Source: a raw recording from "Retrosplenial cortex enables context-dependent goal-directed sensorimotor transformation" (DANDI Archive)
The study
Thirsty head-fixed mice learn to lick for water within 1 s of a 3 ms deflection of one whisker, but only while one of two background noises plays (they alternate every 20 trials). Licking after a 10 ms tone is always rewarded. The authors ask how context changes cortical activity from sensation to movement.

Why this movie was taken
One of many task sessions, in calcium-indicator or calcium-insensitive control mice; this excerpt was not chosen for its content. Awake left dorsal cortex, widefield through the cleared skull; single cells are not resolved. GCaMP6f in layer 2/3 excitatory neurons (line inferred): brighter means more population calcium, but blood volume and movement also alter brightness. One dF/F panel, -5.4% (black) to +9.1% (white), relative to each pixel's 25th percentile in the clip; no haemodynamic correction applied here. Anterior right, lateral up, midline along the bottom; the top right corner is outside the brain. 200 frames, 0.15 s apart, each averaging 15 raw frames; pixels 27.8 µm, enlarged 2x. Brown noise (whisker not rewarded): whisker deflection 2.9 s, no lick response; no-stimulus trial 12.4 s, no lick response; tone 22.7 s, first lick about 23.2 s, water. Other movements are not listed.

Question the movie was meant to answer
Does cortical brightness change around the whisker, no-stimulus and tone trials, and if so where and when?

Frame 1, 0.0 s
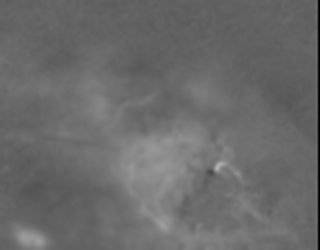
The left dorsal cortex of an awake, thirsty mouse is filmed here at the level of populations: layer 2/3 excitatory neurons carry GCaMP6f (line inferred), which brightens when spiking and synaptic input raise their calcium. From other work, a whisker deflection reaches the contralateral barrel cortex through brainstem and thalamus within tens of milliseconds, then secondary somatosensory and whisker motor cortex; licking engages frontal and orofacial motor areas, and movement itself raises activity widely. The experiment asks whether context changes that passage. Here brown noise makes the whisker deflection unrewarded, while the tone still earns water, so a whisker trial without licking can be compared with a tone trial ending in licking.

Nearly 3 s before the deflection, the cortex is already unevenly active. A broad medial region midway along the hemisphere, probably medial sensorimotor cortex including limb territory, sits modestly above its low reference. A compact patch at the posterior midline is bright too, but it lies well behind the mapped retrosplenial site, and a calcium-insensitive GFP mouse from this dataset brightens at nearly the same place, so it probably reports blood or brain position. Lateral cortex, where the barrel field should lie, is mostly near baseline, with faint patches. This could reflect spontaneous activity or an unrecorded movement such as a postural shift. The sharp curved lines follow vessels, so blood volume or brain motion contributes there, and perhaps to the diffuse signal too.

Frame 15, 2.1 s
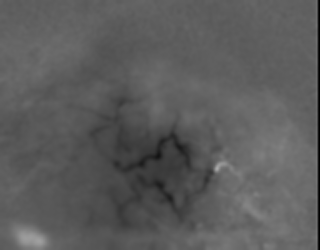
Before any stimulus, the cortex produces a burst of its own and then probably the blood response to it. The medial sensorimotor population brightens further by 0.3 s, stays high to about 1.4 s and has dropped below its starting level by 1.8 s, which suggests a calcium rise lasting about a second, perhaps with an unlisted limb or postural movement. Posterior cortex, probably parietal or visual areas, brightens in shifting patches from 0.6 s and most strongly at 1.7-1.8 s, then loses this activity within 0.3 s.

Branching surface vessels over the medial region begin to darken by 0.6 s and deepen sharply at 1.8-2.1 s, as the tissue between them falls below its earlier level. That order and delay fit functional hyperaemia: active neurons and glia dilate arterioles, and the added haemoglobin absorbs light. A calcium-insensitive GFP mouse from this dataset also shows medial vessels and tissue darkening together, so the dimming need not mean neuronal silence, though decaying calcium probably contributes, and brain motion could sharpen vessel edges. The whisker deflection will arrive on this unsettled baseline.

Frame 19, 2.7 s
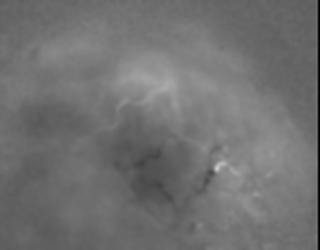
Lateral cortex becomes active by itself just before the stimulus. A population in the mid-lateral cortex, probably face somatosensory cortex between the mapped whisker and tongue/jaw areas, brightens from 2.5 s and more strongly by 2.7 s, with a weaker rise around it that includes the whisker area. Since the deflection comes at 2.9 s, this cannot be a whisker response; spontaneous activity, or self-generated whisker or face movement, is a likely source. Any evoked signal here must be judged against this rise.

Meanwhile the dark medial vessels fade steadily, as expected if the earlier dilation is receding, although the tissue between them stays low. Vessels crossing the lateral patch now stand out bright, so reduced blood volume or slight brain motion probably adds to the neuronal signal there. Slow vasomotion could also produce part of this cycle.

The posterior midline patch fades away by 2.7 s, which fits a small shift of the brain, while posterior cortex dims through 2.4 s and then partly recovers, so regions are not changing in unison.

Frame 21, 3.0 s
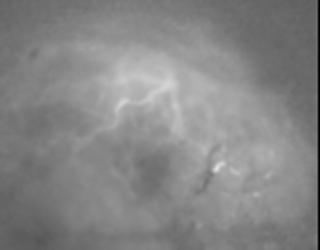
A probable whisker response appears in barrel cortex on top of the rise that was already under way. The lateral face population brightens further by 2.9 s, in the same place as before the stimulus, and a compact anterolateral population, perhaps orofacial, joins it. By 3.0 s, just after the deflection, a new compact focus stands out at the mapped primary whisker area, which gains about 1.9% in 0.15 s while the hemisphere gains about 0.7%; the mapped secondary whisker area shows a fainter local gain. Local contrast at the primary site takes its largest single step of the clip here.

This place and time fit the paired whisker S1 and S2 responses reported with similar imaging (PMC8285666), and whisker trials in other calcium-indicator recordings from this dataset show a focus there at the same moment, while a GFP control does not. It remains one trial, on a rising background, beside a bright vessel.

The wider rise, which includes posterior and medial territory, began before the deflection, so arousal or movement is more likely than spread from barrel cortex. The medial dark vessels largely disappear and lateral vessels brighten, so falling blood volume or motion probably adds to it.

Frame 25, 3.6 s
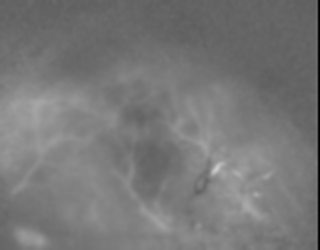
The lateral sensorimotor cortex winds down after the deflection, while activity shifts to posterior cortex. The focus at the mapped whisker area holds its level at 3.1 s, fades through 3.3 s and no longer stands out by 3.5 s, as expected of GCaMP6f after a brief volley. The larger face population just anterior to it is already dimmer at 3.1 s and falls faster from 3.3 s, so the two differ slightly in time course; rising blood volume could deepen both losses.

Posterior cortex, probably visual or parietal, brightens by 3.5 s, and the posterior midline patch reappears and strengthens by 3.6 s. Posterior cortex was active before the stimulus, so this may be recurring spontaneous or movement-related activity rather than a sensory relay; the midline patch more probably follows brain position.

Lateral vessels lose their brightness as posterior and medial vessels become bright. Medial vessels that were dark at 2.1 s have thus reversed, suggesting reduced blood volume there, or brain motion, while the tissue between them stays low. Anterior cortex fades more modestly, with no clear motor surge, consistent with the absence of licking.

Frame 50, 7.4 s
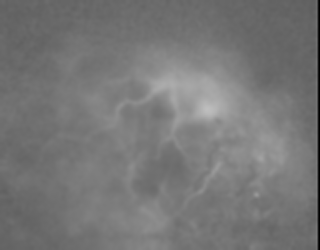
The cortex keeps generating its own activity with no task stimulus, and regions take turns rather than holding a whisker-evoked state. Most of the hemisphere is dim at 4.2 s, as expected if calcium decays after the rise around the deflection; delayed hyperaemia may add to this, though lateral vessels do not darken clearly. Posterior cortex rises modestly at 4.5-4.8 s. The face somatosensory population anterior to the whisker area then brightens again by 5.4 s and remains active at 6.2 s. Posterior, lateral and frontal cortex rise together at 6.8 s, but posterior cortex has dropped by 7.4 s, leaving the face population and, brightest of all, a compact focus anterior to it, close to the mapped tongue and jaw area.

A broad rise that narrows this quickly fits a brief arousal change or unlisted movement, with facial, tongue or jaw movement a guess for the lateral foci. The population that rose before the deflection thus recurs without one, which confirms that its rise was not a whisker response.

Medial tissue stays low, and the posterior midline patch disappears by 6.2 s. Bright branching vessels laterally suggest that blood volume or brain motion still contributes.

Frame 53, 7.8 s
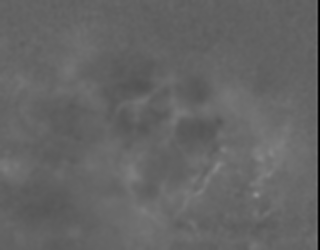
The lateral sensorimotor bout ends here, and its neurons probably stop firing nearly together. At 7.5 s the broad activity resolves into two populations, the compact anterior focus and another posterolateral to it, within the presumed somatosensory territory. Both weaken by 7.7 s, when the anterior one forms a band reaching medially toward a vessel, and both collapse by 7.8 s, leaving parts of that tissue darker than their surroundings. Frontal cortex has faded too.

GCaMP6f can lose much of its signal in a few hundred milliseconds once spiking stops, so synchronous withdrawal of drive, perhaps at the end of an unlisted whisker, face or limb movement, is plausible. Inhibition may sharpen it. The last drop is steep enough that motion or blood volume may contribute, but the vessels do not turn dark as they did at 2.1 s, so hyperaemia alone explains it poorly. Small posterior patches persist, so the shutdown is not uniform.

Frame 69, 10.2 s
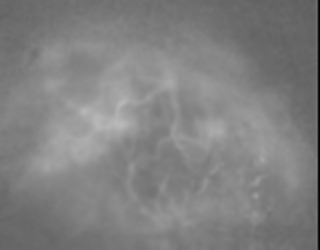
The cortex moves from brief, local activity to a broad spontaneous rise, more than 2 s before the no-stimulus trial. A frontal band near anterolateral motor cortex brightens at 8.2 s but is gone by 8.6 s. A compact population in mid-hemisphere sensorimotor cortex, medial and anterior to the mapped whisker area, then peaks at 8.7 s, is fading by 9.0 s and has gone by 9.4 s. From 9.8 s posterior cortex, probably parietal and visual areas, recruits strongly in a band that reaches the whisker area, and by 10.2 s lateral cortex, a frontal arc and a compact anterior sensorimotor focus have joined, while medial tissue lags. Rising arousal or an unlisted movement could drive such widespread recruitment through neuromodulators and thalamus; this is a guess.

A dark patch near the lateral bout's anterior focus persists to 9.0 s and shrinks by 9.8 s. That delay suits hyperaemia after the bout, perhaps with reduced firing. Lateral vessels brighten from 9.4 s, before the broad rise peaks, and the whole hemisphere of a GFP mouse in this dataset swings by similar amounts, so falling blood volume or brain motion may supply much of the diffuse part; the sharper foci are more safely calcium. A rise this large without a stimulus sets a high bar for calling any evoked response.

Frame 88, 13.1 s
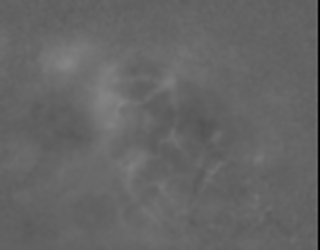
The broad rise breaks up into populations that take turns, and the no-stimulus trial (12.4 s) falls in the middle of this sequence. By 11.1 s a strong focus in the face somatosensory cortex, with the smaller anterior sensorimotor focus, stands out as posterior cortex dims. At 11.7 s the lateral focus is gone, while activity occupies the anterior focus, a band reaching medially and forward, and again posterior cortex. At 12.2 s two compact posterior populations, perhaps lateral visual and, at the mapped auditory site, auditory cortex, are brightest.

The lateral focus returns in the frame covering the start of the trial, at about 12.5 s, and the anterior one, near the tongue and jaw area, joins it at 12.6 s as posterior cortex falls dark. Both have faded by 13.1 s, when a weaker patch brightens around the posterior edge of the whisker area and another remains near auditory cortex. No whisker was deflected, and a similar pair was active before the trial, so spontaneous or movement-related co-activation through shared sensorimotor connections is likely. The lateral focus lies anterior to the whisker area, which shows no local step here, so position helps separate it from a whisker response.

Darkening near recently active foci fits calcium decay plus local hyperaemia, although the large vessels stay bright.

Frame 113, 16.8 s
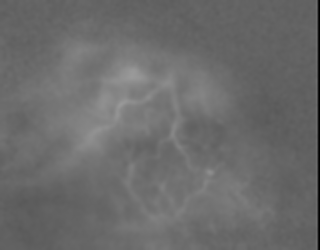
With no task stimulus, the cortex passes from a lull to its sharpest focal event since the no-stimulus trial. Small activity starts first, in medial frontal cortex at 13.7 s; at about 14.0 s sensorimotor cortex in mid-hemisphere fires a brief, strong burst together with auditory cortex, where weaker activity remains at 14.3 s. By 15.0 s that sensorimotor tissue is dark and its vessels have lost their bright contrast, which fits hyperaemia about a second after the burst, probably with reduced firing.

At 15.3-15.6 s posterior cortex, probably parietal or posterior somatosensory, leads a ring of activity reaching frontal and medial areas around this low centre. By 16.2 s face somatosensory cortex anterior to the whisker area is intensely active, gaining about 4% in one frame, with a weaker frontal patch near anterolateral motor cortex. The activity then extends forward over the tongue and jaw area. In other work these orofacial sensory and frontal areas both serve licking and jaw movement, so unlisted facial or mouth movement could recruit such a pair; this is a guess.

By 16.8 s that peak has collapsed, leaving weaker flanking activity. The vessels remain bright, so marked hyperaemia has not followed yet. Without a deflection, this event shows how strong a spontaneous focus can be.

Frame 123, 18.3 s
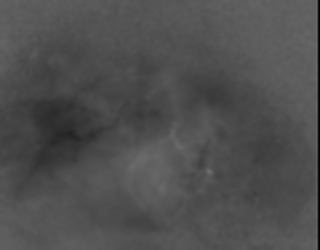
Another spontaneous bout sweeps the hemisphere and ends in what looks like a blood response. Posterior cortex, probably visual or parietal, and an anterolateral sensorimotor focus brighten by 17.1 s. By 17.2 s the anterolateral focus has gone, while presumed somatosensory cortex, a smaller neighbour medial to it and a medial frontal patch join the still-active posterior population. Anterolateral tissue is dark by 17.6 s, but the posterior and somatosensory populations stay active, then fall steeply by 17.9 s, leaving small mid-hemisphere foci that fade next. No stimulus explains this; arousal or unlisted movement may.

The posterior vessel, bright at 16.8 s, turns dark at 18.0 s and darker at 18.3 s, along with the surrounding tissue. Coming about a second after that tissue became active, this fits the hyperaemia that had not appeared by 16.8 s, added to calcium decay; brain motion could sharpen the vessel. Medial sensorimotor cortex stays relatively bright, so the dimming is uneven, and the baseline before the tone remains unsettled.

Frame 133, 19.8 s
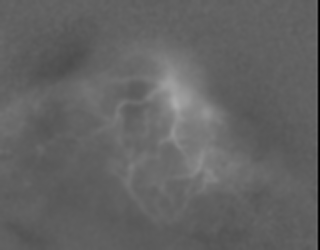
Lateral sensorimotor cortex restarts while posterior cortex recovers from its probable blood response, nearly 3 s before the tone. The posterior vessel is sharpest at 18.3 s, but the tissue around it stays dark through 19.1 s, then lightens until only a posterolateral patch remains at 19.8 s. This fits arterial dilation followed by blood filling and leaving the smaller vessels, though calcium decay may share the dimming.

Populations meanwhile take turns. A compact anterolateral one near the tongue and jaw area flashes at 18.6 s, medial sensorimotor cortex peaks near 19.1 s, and lateral somatosensory cortex bordering the two mapped whisker areas, with a weaker frontal patch, leads at 19.2 s, then fades by 19.5 s. By 19.8 s a stronger band is active anterior to it, reaching toward the tongue and jaw area. Such handovers could reflect successive unlisted whisker, face or limb movements, or spontaneous activity passing through shared connections.

Branching vessels brighten, including an anteromedial one that was dark at 18.6 s, so falling blood volume or brain motion probably adds to the late rise.

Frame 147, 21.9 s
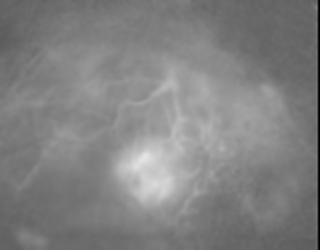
Medial sensorimotor cortex fires up into one of the strongest bouts so far, about a second before the tone, so sound cannot have caused it. First, the anterolateral band fades by 20.1 s; at 20.3-20.4 s populations near auditory cortex and at the posterolateral edge of the medial sensorimotor region are active, then weaken. A compact bright spot at 20.6 s lies at the anterolateral margin of the brain, where displacement could mimic orofacial activity. Lateral tissue darkens through 21.1 s as its vessels lose their bright contrast and an anteromedial vessel turns dark. Coming roughly 1-1.5 s after the preceding lateral activity, this fits hyperaemia added to calcium decay.

Between 21.3 and 21.6 s the medial population ignites, and it intensifies by 21.9 s while frontal and posterior cortex rise more weakly. Its position suggests limb territory, so an unlisted limb or postural movement, with arousal recruiting the rest, is a plausible guess. A GFP mouse in this dataset also shows a medial brightening, but of about 3% over a full second; here the tissue gains about 5% in 0.45 s, so most is probably calcium, while blood volume may supply part and much of the diffuse component. The posterior midline patch returns by 20.9 s, before this bout. The tone will meet a cortex already highly active.

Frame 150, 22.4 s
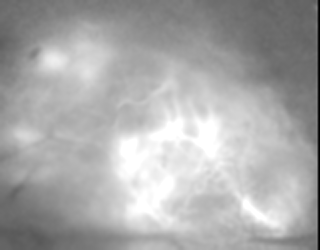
The cortex escalates into its largest bout yet, still before the tone at 22.7 s, so neither sound nor water can be the cause. The medial sensorimotor population climbs only slightly through 22.2 s, while a compact posterior population, probably visual, joins by 22.1 s and the posterior midline patch fades out. Within the next 0.15 s, medial sensorimotor cortex and its neighbour just anterolateral to it reach the display ceiling, a narrow anteromedial strip and two posterolateral foci around the mapped auditory area light up, and the whole hemisphere lifts. Auditory cortex is thus active before any tone, although the background noise continues throughout.

GCaMP6f can rise this fast when many neurons fire together. The spread across presumed limb territory suggests a vigorous unlisted limb or body movement, with arousal or movement signals recruiting the rest. Actual displacement is likely too: a dark patch flashes at the posterolateral corner at 22.2 s, and dark streaks appear along the midline by 22.4 s. A similar anteromedial strip and midline streaks appear in a calcium-insensitive GFP mouse, so shift or blood volume probably exaggerates them here. Any tone response must emerge from this peak.

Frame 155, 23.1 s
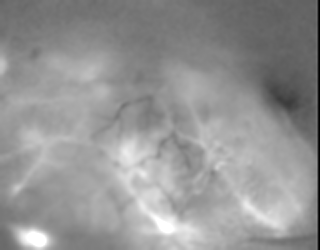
The pre-tone bout has stopped growing when the tone plays (22.7 s), and no separate auditory response emerges. The hemisphere and medial sensorimotor population dim slightly in the frame that spans the tone, then rebound together at 22.8 s, most strongly near the midline, before medial cortex falls steeply by 23.1 s, as expected when firing drops and GFCaMP6f calcium decays. Tissue at the mapped auditory area, already bright before the tone, gains only as much as lateral cortex in general and then fades. Branching vessels over medial cortex darken from 22.9 s, over a second after the bout began, so hyperaemia probably deepens the loss.

The brain also probably shifts at 22.8 s: a posterior midline spot, sharp bright vessels and a dark anterolateral margin appear together and persist. A GFP mouse from this dataset shows the same spot and a dark anterolateral patch around its own lick, which supports displacement. The anteromedial strip fades by 22.6 s and returns with them, so it is probably largely displacement. A tone-triggered postural or jaw movement could cause this, and it makes the rebound unsafe to read as calcium.

Posterolateral foci weaken, and frontal cortex shows no distinct surge before the first lick, about 23.2 s; preparatory activity could be hidden by the falling bout.

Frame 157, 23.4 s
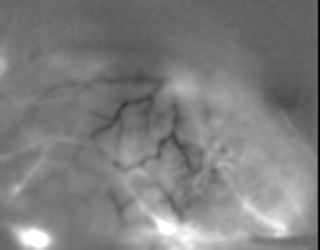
Medial sensorimotor cortex enters the strongest blood response yet as the mouse starts to lick (about 23.2 s). The branching vessels already dark at 23.1 s deepen by 23.4 s, and a long lateral branch and finer side branches join them. About 1 s after the bout's peak, this connected pattern fits dilating arteries feeding the recently active tissue. The bright medial remnant fades steeply at 23.3 s and posterior foci weaken, so falling calcium and added haemoglobin probably act together.

One population resists: a compact anterolateral sensorimotor focus close to the mapped tongue and jaw area emerges from a diffuse band at 23.3 s and is clearer at 23.4 s. It brightens by about 1% in that step while the hemisphere keeps dimming, so its rise is not just contrast with darker surroundings. Licking-related orofacial activity is plausible given place and timing, but similar foci appeared without recorded licks. Frontal cortex falls less than posterior cortex, without a clear surge.

The posterior midline spot and anteromedial strip persist, so the brain probably remains displaced, although the dark anterolateral margin softens by 23.4 s.

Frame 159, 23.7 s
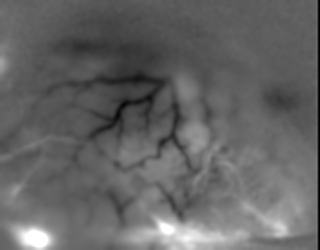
Frontal cortex now loses its activity while the blood response deepens, about half a second into licking. Frontal tissue dims modestly by 23.6 s and steeply by 23.7 s, so the first licks and water bring no broad, sustained frontal rise here. Falling calcium after the earlier bout probably contributes, but the connected medial and lateral vessels reach their darkest yet and a diffuse band lateral to them darkens too. Spreading hyperaemia therefore probably masks any licking-related calcium.

Sensorimotor activity narrows rather than stopping. The anterolateral focus fades, while a compact population medial to it, between dark vessels, emerges at 23.6 s and is clear by 23.7 s. Its appearance against falling surroundings suggests local firing, perhaps linked to jaw, tongue or forelimb movement during licking, although dark vessels sharpen its outline.

The anteromedial strip weakens but the posterior midline spot persists, so the probable displacement relaxes only partly, if at all.

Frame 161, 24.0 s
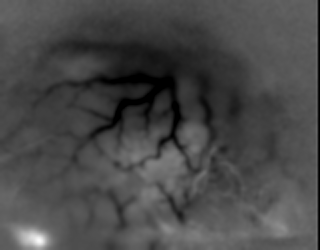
The blood response now dominates the cortex, spreading forward and laterally about 1.5 s after the bout's peak while the mouse is probably still drinking. The connected vessels darken and broaden most where they converge on a lateral trunk, probably a middle cerebral artery branch, and further branches darken anterior to them. In other work, dilation travels upstream along arterial walls from active tissue, which would recruit such a trunk. Lateral and frontal tissue dims with them, so falling fluorescence there cannot be read as neurons falling silent.

Medial sensorimotor tissue between the vessels nearly holds its level, suggesting some calcium persists, perhaps with licking or limb movement. The compact population anterior to it keeps its outline but dims slightly, and the anterolateral focus almost disappears; this weakens the case for fresh licking-related firing.

The bright midline band and anteromedial strip fade markedly by 24.0 s and the posterior midline spot shrinks, so the probable brain displacement is relaxing.

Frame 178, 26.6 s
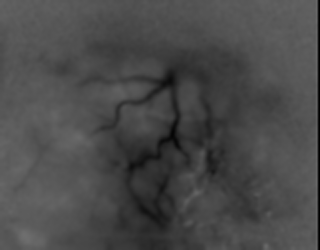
The blood response peaks at 24.9 s, then begins to drain from lateral cortex. Darkness swells around the lateral trunk and across anterolateral cortex to the display floor, about 1.7 s after the first lick, so hyperaemia from licking-related orofacial activity may add to that from the earlier bout. By 26.6 s the deepest darkness has lifted and the vessels are thin, as expected if arteries constrict and blood volume falls, but the trunk, its branches and a lateral band are still dark, so the recovery is incomplete.

Some activity surfaces through this. Posterior populations, probably visual or parietal, brighten at 24.9 s and fade by 25.6 s, while sensorimotor tissue between the posterior vessels rises through 25.2 s. A medial sensorimotor patch is bright at 25.6 s but dark by 26.6 s, with its vessels outlined, suggesting a later local blood response plus falling calcium.

The posterior midline spot strengthens again by 24.6 s, so the brain's apparent return was brief; the spot fades only by 26.6 s. Flashes along the anterolateral brain margin at 24.4 and 25.6 s suggest continued movement, perhaps drinking, which may deepen the lateral dimming.

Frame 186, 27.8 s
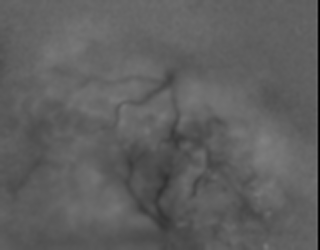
The lateral blood response clears in earnest, as a new frontolateral bout begins about 4 s after the first lick. The dark vessels and the band lateral to them persist through 27.2 s, then fade quickly by 27.6 s, consistent with arterial constriction and falling blood volume, though thin dark lines remain. Anterolateral sensorimotor tissue brightens at 27.3 s and an arc reaching frontal cortex by 27.6 s, nearly holding its level at 27.8 s. Calcium from residual licking or facial movement could drive this, but vascular clearing at the same moment could produce much of it.

Other regions follow different cycles. Medial sensorimotor tissue is darkest at 26.7-26.9 s and then lightens slowly, while an anteromedial vessel turns from bright to dark, suggesting local blood filling or displacement. A small posterior population, perhaps visual or parietal, flashes at 27.0-27.2 s. Nearby posterolateral tissue then dims as a vessel darkens, which fits calcium decay plus local hyperaemia. The posterior midline patch is gone by 27.3 s, as expected if the brain has settled back.

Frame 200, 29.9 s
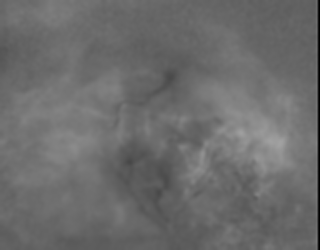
Lateral and frontal cortex produce one more broad bout, which then contracts to a frontal focus, about 5-7 s after the first lick. A small posterolateral population, perhaps auditory or higher visual cortex, flashes at 28.1 s as the frontolateral arc strengthens. By 28.5 s activity spans lateral and posterior cortex while the dark lateral vessels nearly vanish, so falling blood volume probably exaggerates the rise. Medial sensorimotor tissue stays dark, so recruitment is uneven.

The lateral trunk darkens again by 29.1 s as surrounding tissue dims, which fits renewed hyperaemia plus calcium decay, or slow vasomotion. A frontal population between the mapped tongue/jaw and anterolateral motor sites instead stands out through 29.6 s and still holds at 29.9 s; residual licking or facial movement is a guess.

Brightness thus changed around all three trials, but equally large changes occurred without stimuli. Size alone therefore identifies nothing. Position and timing do better: a small local step at the mapped whisker area just after the deflection is probably a whisker response, and the focus near the tongue and jaw area at 23.4 s is a licking candidate, while no tone response separates from the earlier bout. Firm attribution needs many aligned trials, haemodynamic correction and calcium-insensitive controls.

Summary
Layer 2/3 excitatory populations in this awake mouse are active in changing combinations throughout, with blood responses and probable brain movement superimposed. Before the whisker deflection (2.9 s), medial sensorimotor cortex brightens and fades, its vessels darken, and face somatosensory cortex just anterior to the whisker area begins rising by 2.5 s. At 3.0 s a small new focus appears at the mapped whisker area within this rise, and all of it winds down by 3.6 s. Without stimuli, lateral sensorimotor cortex is active again at 5.4-7.7 s, the hemisphere rises broadly around 10.2 s, mid-hemisphere sensorimotor cortex bursts at about 14.0 s, and a sharp lateral focus peaks at 16.2 s. Fast falls fit calcium decay when firing stops.

Medial sensorimotor cortex starts the largest bout by 21.6 s and is at the display ceiling by 22.4 s, before the tone (22.7 s). The hemisphere dips and rebounds around the tone, and medial cortex falls steeply as the mouse nears its first lick (about 23.2 s). Connected vessels then darken, greatest at 24.9 s, and largely clear by about 27.6 s, as expected from hyperaemia. A frontolateral bout follows, contracting to a frontal focus by 29.6-29.9 s.

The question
Yes, brightness changes around all three trials, but only parts can be tied to trial events. Whisker: the broad rise starts before the deflection, yet at 3.0 s the mapped whisker area adds a compact local gain, its largest local step of the clip, fading within about 0.5 s. The same place and moment light up in other calcium recordings of this dataset and not in a GFP mouse, so a whisker response is probable, even though whisker is unrewarded here. No-stimulus: a lateral focus appears at about 12.5 s and an anterior one at 12.6 s, but they lie anterior to the whisker area and resemble spontaneous pairs. Tone: the bout precedes it, auditory cortex is already active, and the rebound at 22.8 s coincides with probable displacement. Licking: the focus near the tongue and jaw area at 23.4 s brightens while the hemisphere dims and is the best candidate, but a similar one appears at 7.4 s without recorded licks. With one trial of each type and only brown noise, context cannot be tested.

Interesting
1. The posterior midline patch probably reports brain position or blood, not cortex. It occupies the same place at 0.0 and 23.4 s, jumps to the display ceiling within one frame at 22.8 s, lies well behind the mapped retrosplenial site, and has a counterpart in a calcium-insensitive GFP mouse. Posture or jaw movement could cause it. Registration of the raw images and body video would test this.

2. Vascular responses seem to depend on region or state. Vessels darken about 1-1.5 s after several bouts, close to the 1.3-2 s time to peak dilation after a brief whisker stimulus in awake mice (PMC7481125), but lateral vessels stay bright after the bout ending at 7.8 s. Bout size, arousal or vasomotion could explain this; confidence is low to moderate. Simultaneous haemoglobin imaging and pupil tracking would separate them.

3. Lateral and anterior face foci recur as a pair at 7.5 and 12.6 s without a deflection. This could be shared connectivity or self-generated facial, jaw or whisker movement; the recurrence is clear, the cause a guess. Face video and silencing one focus while imaging the other would test it.

